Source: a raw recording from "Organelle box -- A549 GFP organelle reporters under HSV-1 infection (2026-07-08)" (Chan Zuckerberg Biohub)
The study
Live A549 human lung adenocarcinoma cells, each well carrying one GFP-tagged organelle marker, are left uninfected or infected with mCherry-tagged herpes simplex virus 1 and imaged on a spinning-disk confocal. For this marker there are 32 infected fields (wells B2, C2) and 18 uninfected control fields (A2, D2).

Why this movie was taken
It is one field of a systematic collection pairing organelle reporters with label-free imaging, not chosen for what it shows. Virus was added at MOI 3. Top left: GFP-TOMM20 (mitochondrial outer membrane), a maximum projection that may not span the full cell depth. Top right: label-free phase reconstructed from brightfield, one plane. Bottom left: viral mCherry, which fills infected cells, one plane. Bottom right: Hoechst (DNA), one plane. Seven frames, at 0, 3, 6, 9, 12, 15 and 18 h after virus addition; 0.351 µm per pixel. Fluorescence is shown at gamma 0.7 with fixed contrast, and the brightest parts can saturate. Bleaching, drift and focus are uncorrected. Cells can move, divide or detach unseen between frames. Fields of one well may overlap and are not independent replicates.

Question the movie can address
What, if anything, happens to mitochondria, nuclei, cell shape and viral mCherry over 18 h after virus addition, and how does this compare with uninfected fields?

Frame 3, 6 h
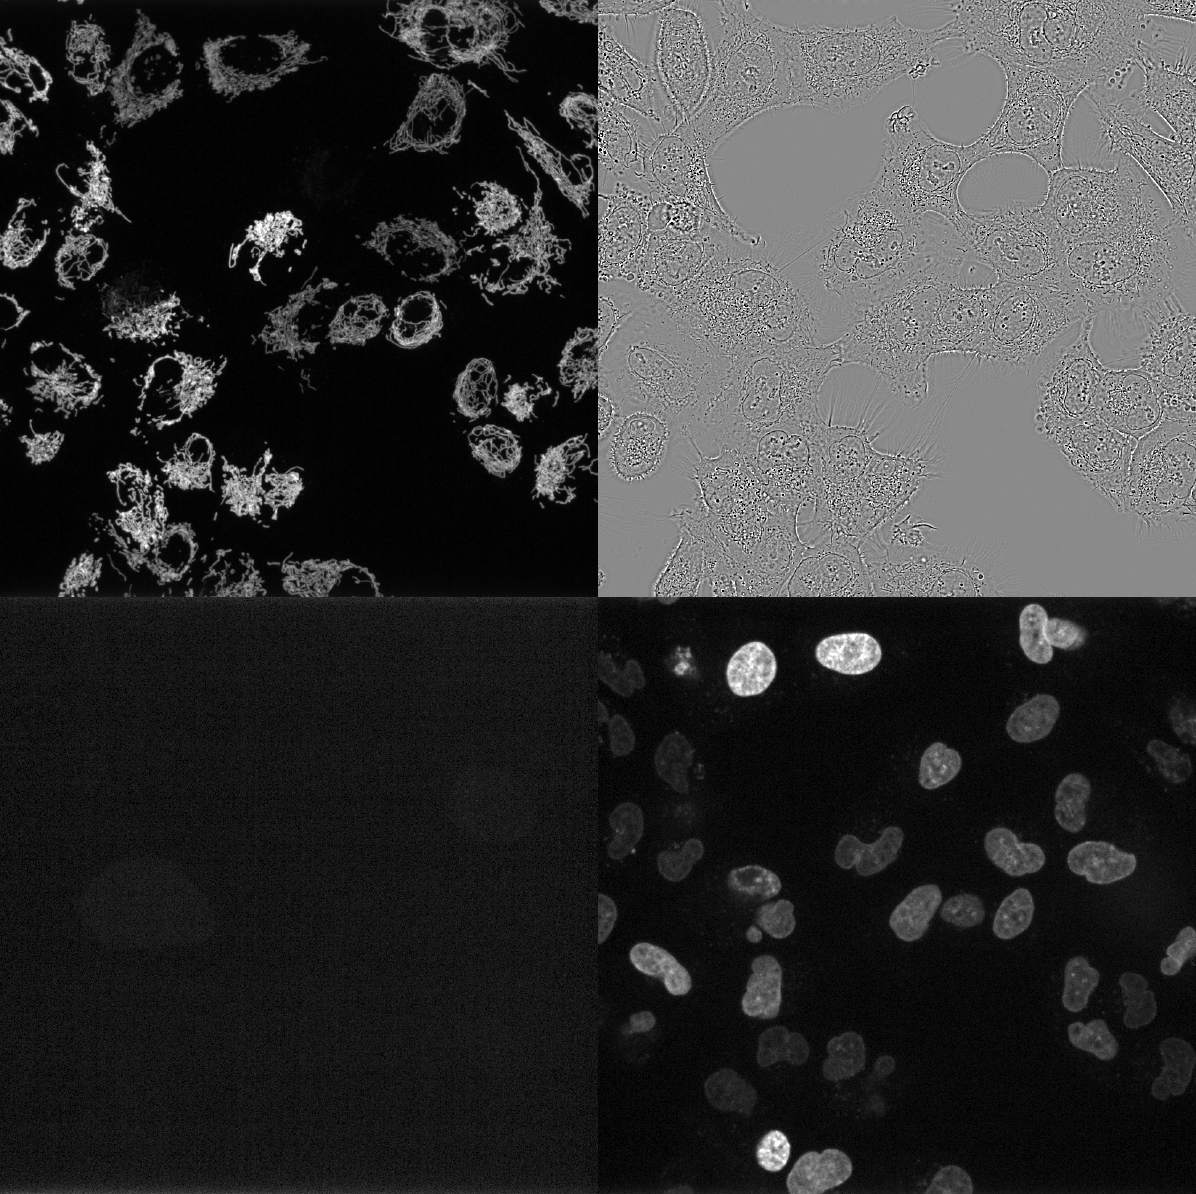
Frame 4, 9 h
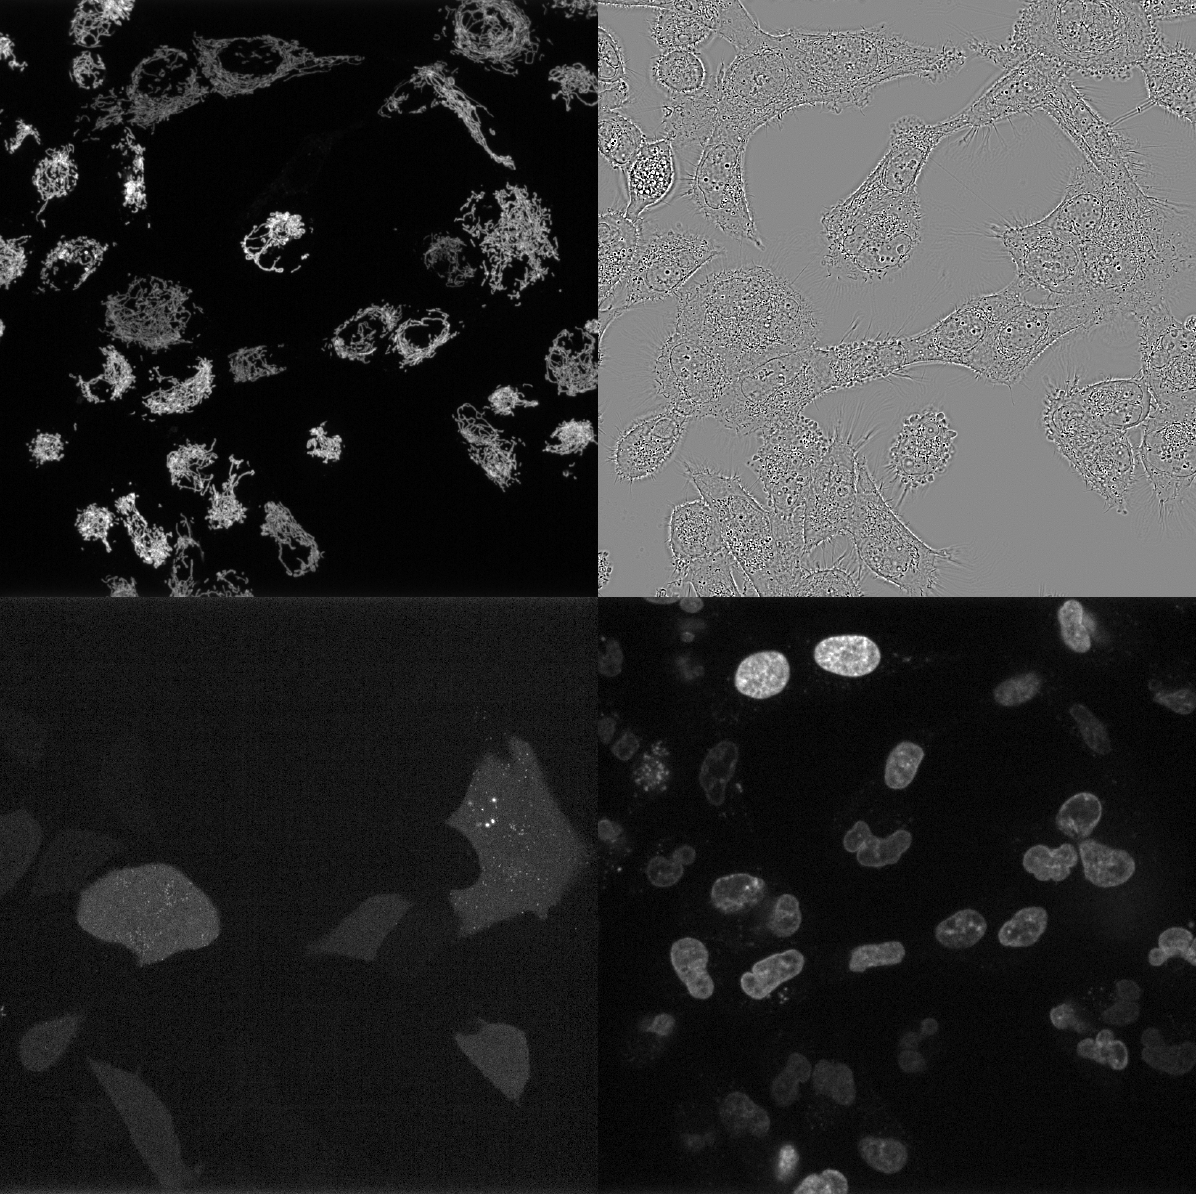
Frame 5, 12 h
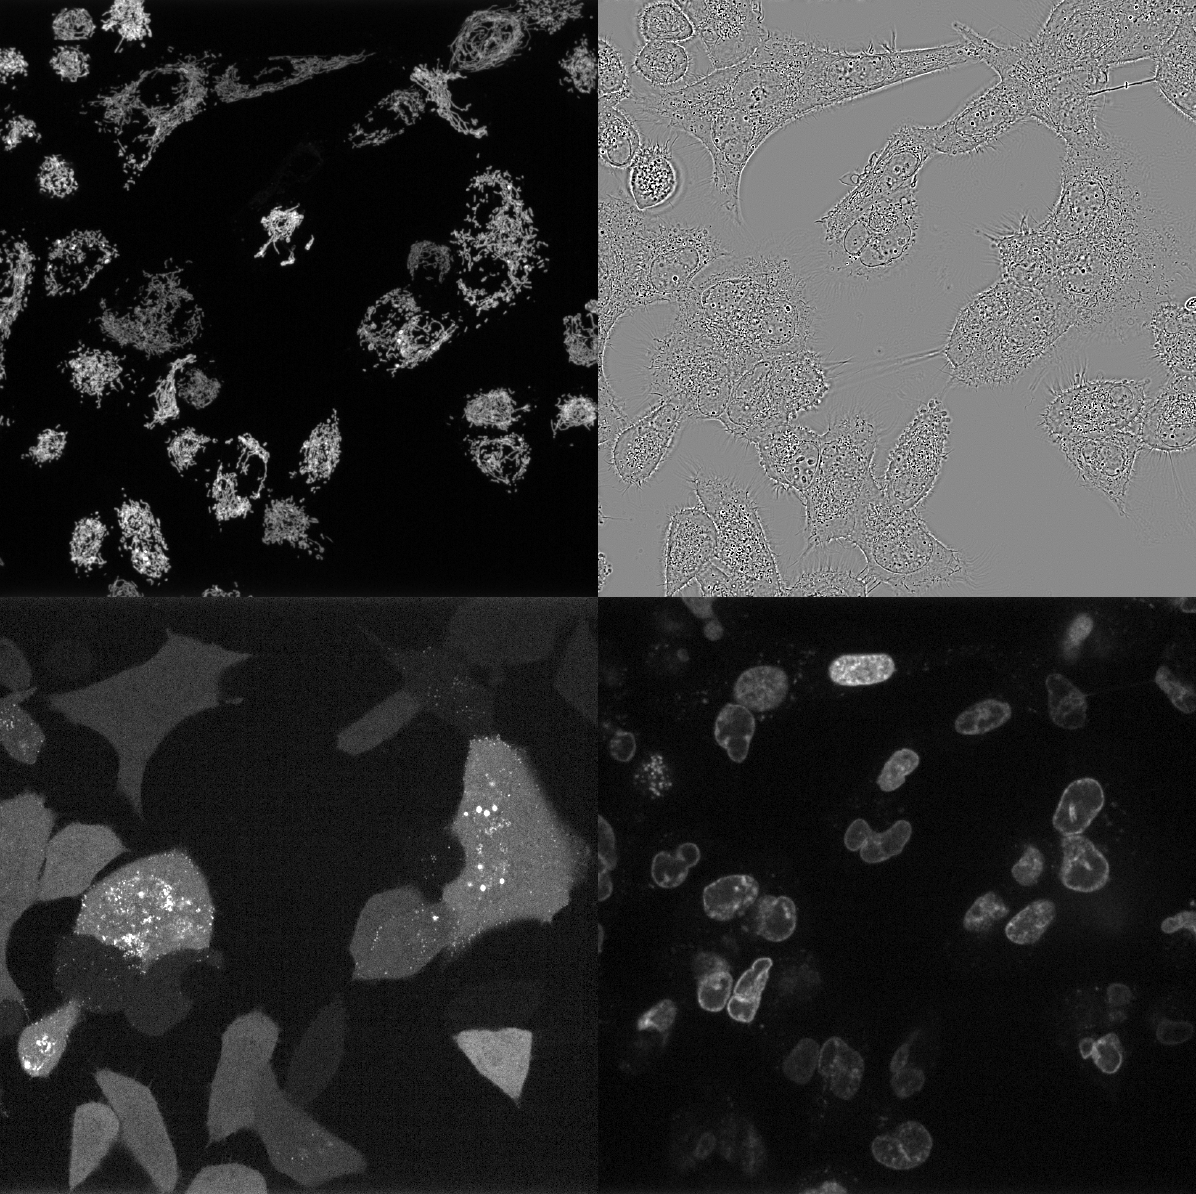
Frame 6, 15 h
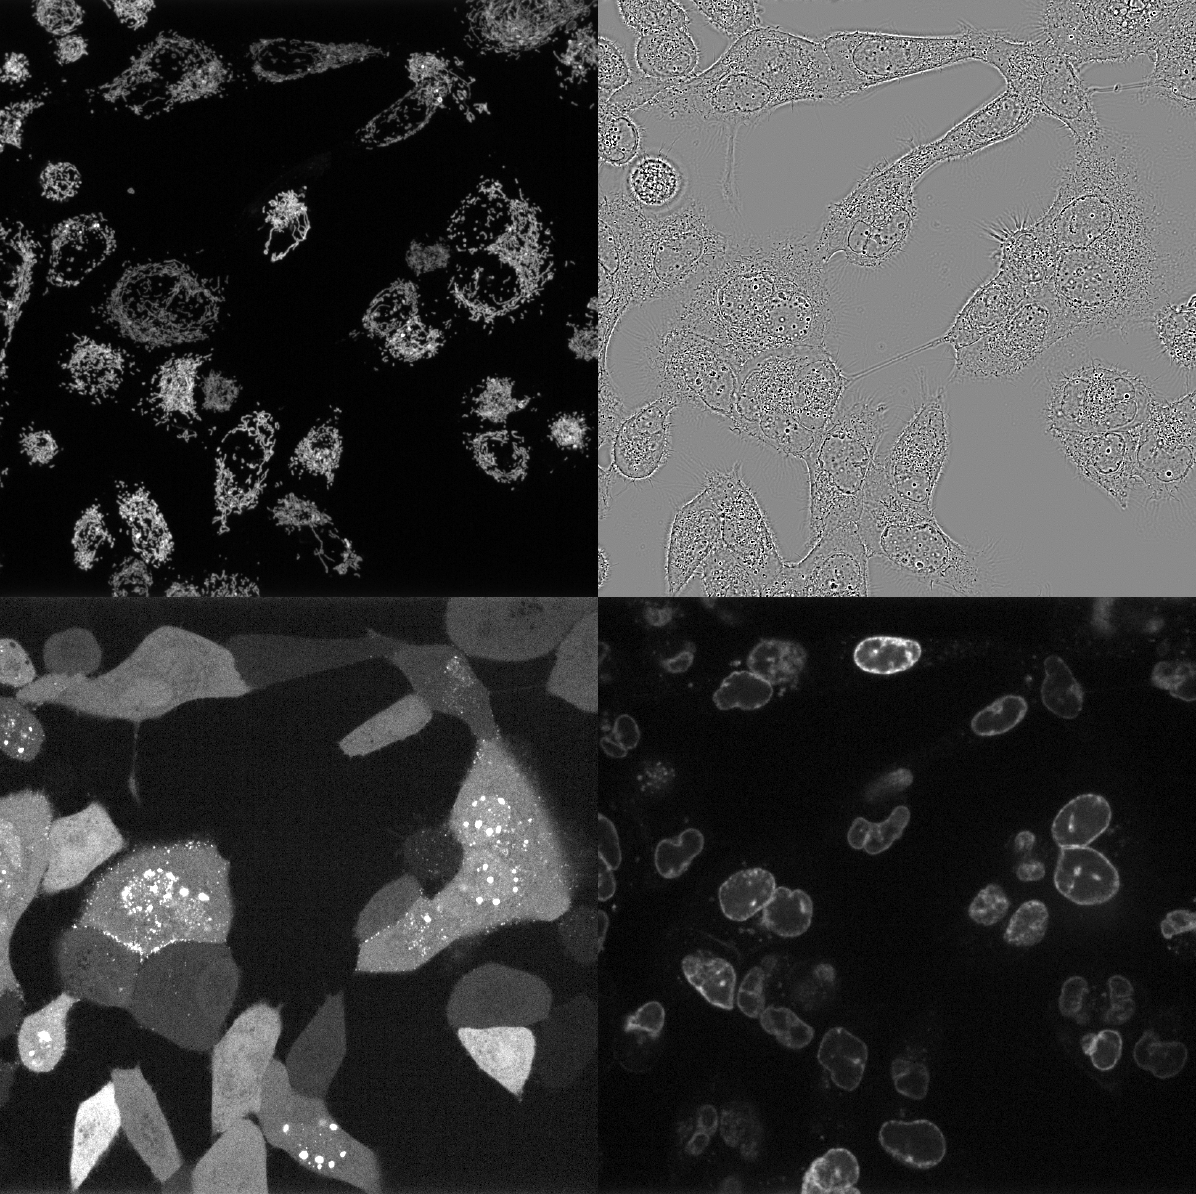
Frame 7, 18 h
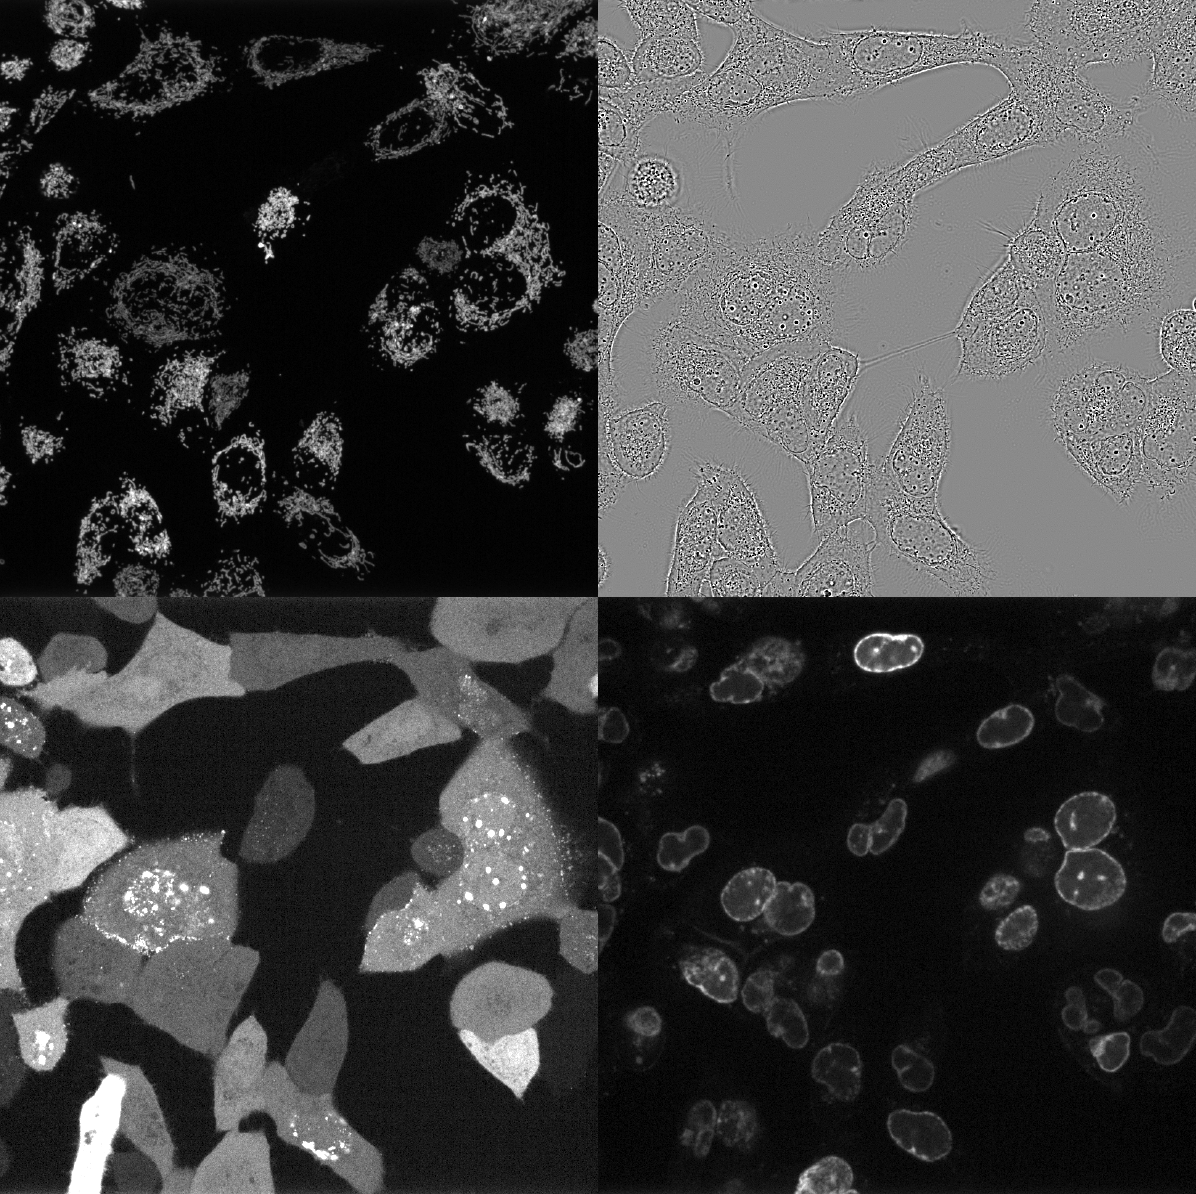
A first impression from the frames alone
The first two mCherry-positive areas both become probable syncytia, with mitochondrial networks merging. Seen: the left area has one even mCherry level over two nuclei at 6 h, and its separate dim and bright GFP-TOMM20 networks become one intermediate network by 9 h. The right signal covers one nucleus at 6 h and two by 9 h. Known: HSV glycoproteins can fuse cells, though many wild-type strains do so weakly. Inference: fusion is early and linked to the earliest expression, either because early expression drives it or because pooling genomes speeds expression. Unequal TOMM20 level acts as an accidental content-mixing reporter. Overlap or a pre-existing binucleate cell remains possible on the right.

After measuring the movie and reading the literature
Infected cells fuse and their mitochondrial label spreads
In this herpesvirus-infected field, both of the first areas to show viral protein became cells with two nuclei by 9 hours, and in one of them a mitochondrial label that only one partner carried at 3 hours was spread almost evenly through the joined cell.

What could not be tested comes first. No fusion block, membrane dye, second mitochondrial colour or frames closer than 3 h exist, so viral cause and the route of label movement are inferred. The uninfected fields contain no GFP-null cell, so the mixing test has no true negative control.

What is seen: both early mCherry areas in this movie, 2 of 2, became two-nucleus cells. On the left, a GFP-poor cell and a bright cell lie side by side at 3 h. At 6 h viral mCherry is level over both nuclei and dim tubules have entered the formerly empty side; by 9 h one network of intermediate brightness fills the cell. The upper share of GFP goes 2%, 14%, 32%, and the variation along tubules halves. The pair's total follows the field's per-cell decline (0.84 and 0.78 against 0.84 and 0.83), although it is 22% high against total field signal. On the right, a cell-free gap separates the partners at 3 h, only one expresses at 6 h, and both share an outline at 9 h. Both were bright, so that pair shows cell fusion but not label exchange.

A maximum projection can stack two cells, but it would not dim the bright partner while filling the empty one, nor level single-plane mCherry.

Mixing repeats once, in C_2_0 of the same well: null-side share 3%, 2.7%, 27%. There the total fell faster than in the field, and mCherry at 6 h was graded, so neither conservation nor the order of mixing is established. Fusion without a mixing test is also seen in B_2_8. One infected GFP-null cell that did not fuse stayed null. Two uninfected fields showed no comparable merging by eye.

The proposed link with earliest expression is undecided. By eye, 6 of 11 early areas had fused by 9 h, with 0 of 2 in B_2_12. An automated count gave 3 of 6 early and 3 of 15 late areas, with known errors in both directions. In the right pair expression preceded fusion.

HSV-1 syncytia are known, usually from syncytial variants or drug treatment. The nearest opened paper on mitochondria shows protein mixing after PEG fusion of uninfected HeLa cells. What remains new is a live view of outer-membrane label spreading in two pairs of cells fused during HSV-1 infection: a modest new case of known processes.

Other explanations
1. Overlap or a pre-existing binucleate cell. Right: a cell-free gap at 3 h. Left: label equalises and the bright partner dims. 3-5%.
2. Infection turns on the GFP transgene in the null cell. One C_2_0 GFP-null cell reaches mCherry 475 at 18 h yet stays at 8-19 GFP units (its 6 h value is a mis-tracked neighbour). One cell only. About 3%.
3. Fusion or failed division unrelated to virus. No mitosis seen at 3 h sampling; no comparable merging in two uninfected fields; a dim D_2_4 cell stays distinct in the images beside bright neighbours. The controls are weak: no GFP-null cell, no cytoplasmic dye, two fields by eye. About 5%.
4. Fusion caused directly by input virions: the cells are still separate at 3 h, but timing does not exclude it. 5-10%.
5. Newly made viral glycoproteins, from a syncytial variant or from ordinary virus in these cells: the likeliest route, but the record names no strain, so the two cannot be separated.

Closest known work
Nearest opened: PMC2912852 (passages read). PEG-fused HeLa cells with differently tagged inner-membrane complexes: hybrid mitochondria by 2 h, full mixing in 10-24 h; it cites homogeneous mixing of matrix and outer-membrane proteins as already described. Same: label mixing after cell fusion over hours. Differs: chemical fusion, uninfected, inner membrane. Left as new: the same kind of mixing followed live in cells fused during HSV-1 infection.
PMC5962101 (passages read): HSV-1 in Vero cells; fusion is rare with wild-type virus, is induced by salubrinal or syncytial mutations, with a drug-sensitive window from about 4 h; gBsyn prefers uninfected neighbours. Differs: passages read have no mitochondria and use bulk counts.
PMC13556964 (opened for a word search): review of syncytium-forming HSV-1; no passage on mitochondria or A549 returned.
PMC3698045 (opened for a word search): HSV-1 in A549; no match for syncytia, fusion or multinucleate cells.
Not opened, abstracts only: PMC11166935 (SARS-CoV-2, mitochondria and syncytia, label-free), PMC10892784 (hyperfusogenic HSV-1 gB).

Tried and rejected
Listing GFP-low nuclei for a control rate: controls have none below 20% of the median. Nearest-nucleus tracking jumped to a neighbour (main GFP-null cell at 15 h, C_2_0 at 6 h) or lost the cell; those points are unused. Cell-to-cell GFP spread did not fall in infected fields (CV 0.31-0.49; controls 0.19-0.35), so there is no field-wide equalising. Automated mCherry segmentation splits lobed nuclei, fragments dim areas and misses cells that moved; at 12 h it gives multinucleate late areas in 8 of 28 interior areas, an upper-end figure for the same reason. My first statement that C_2_0 mCherry was already shared at 6 h is withdrawn: it is graded. My first use of field total as the only reference was replaced by the per-cell ring median. Control fields have no cytoplasmic label, so no matched count of binucleate cells was made.

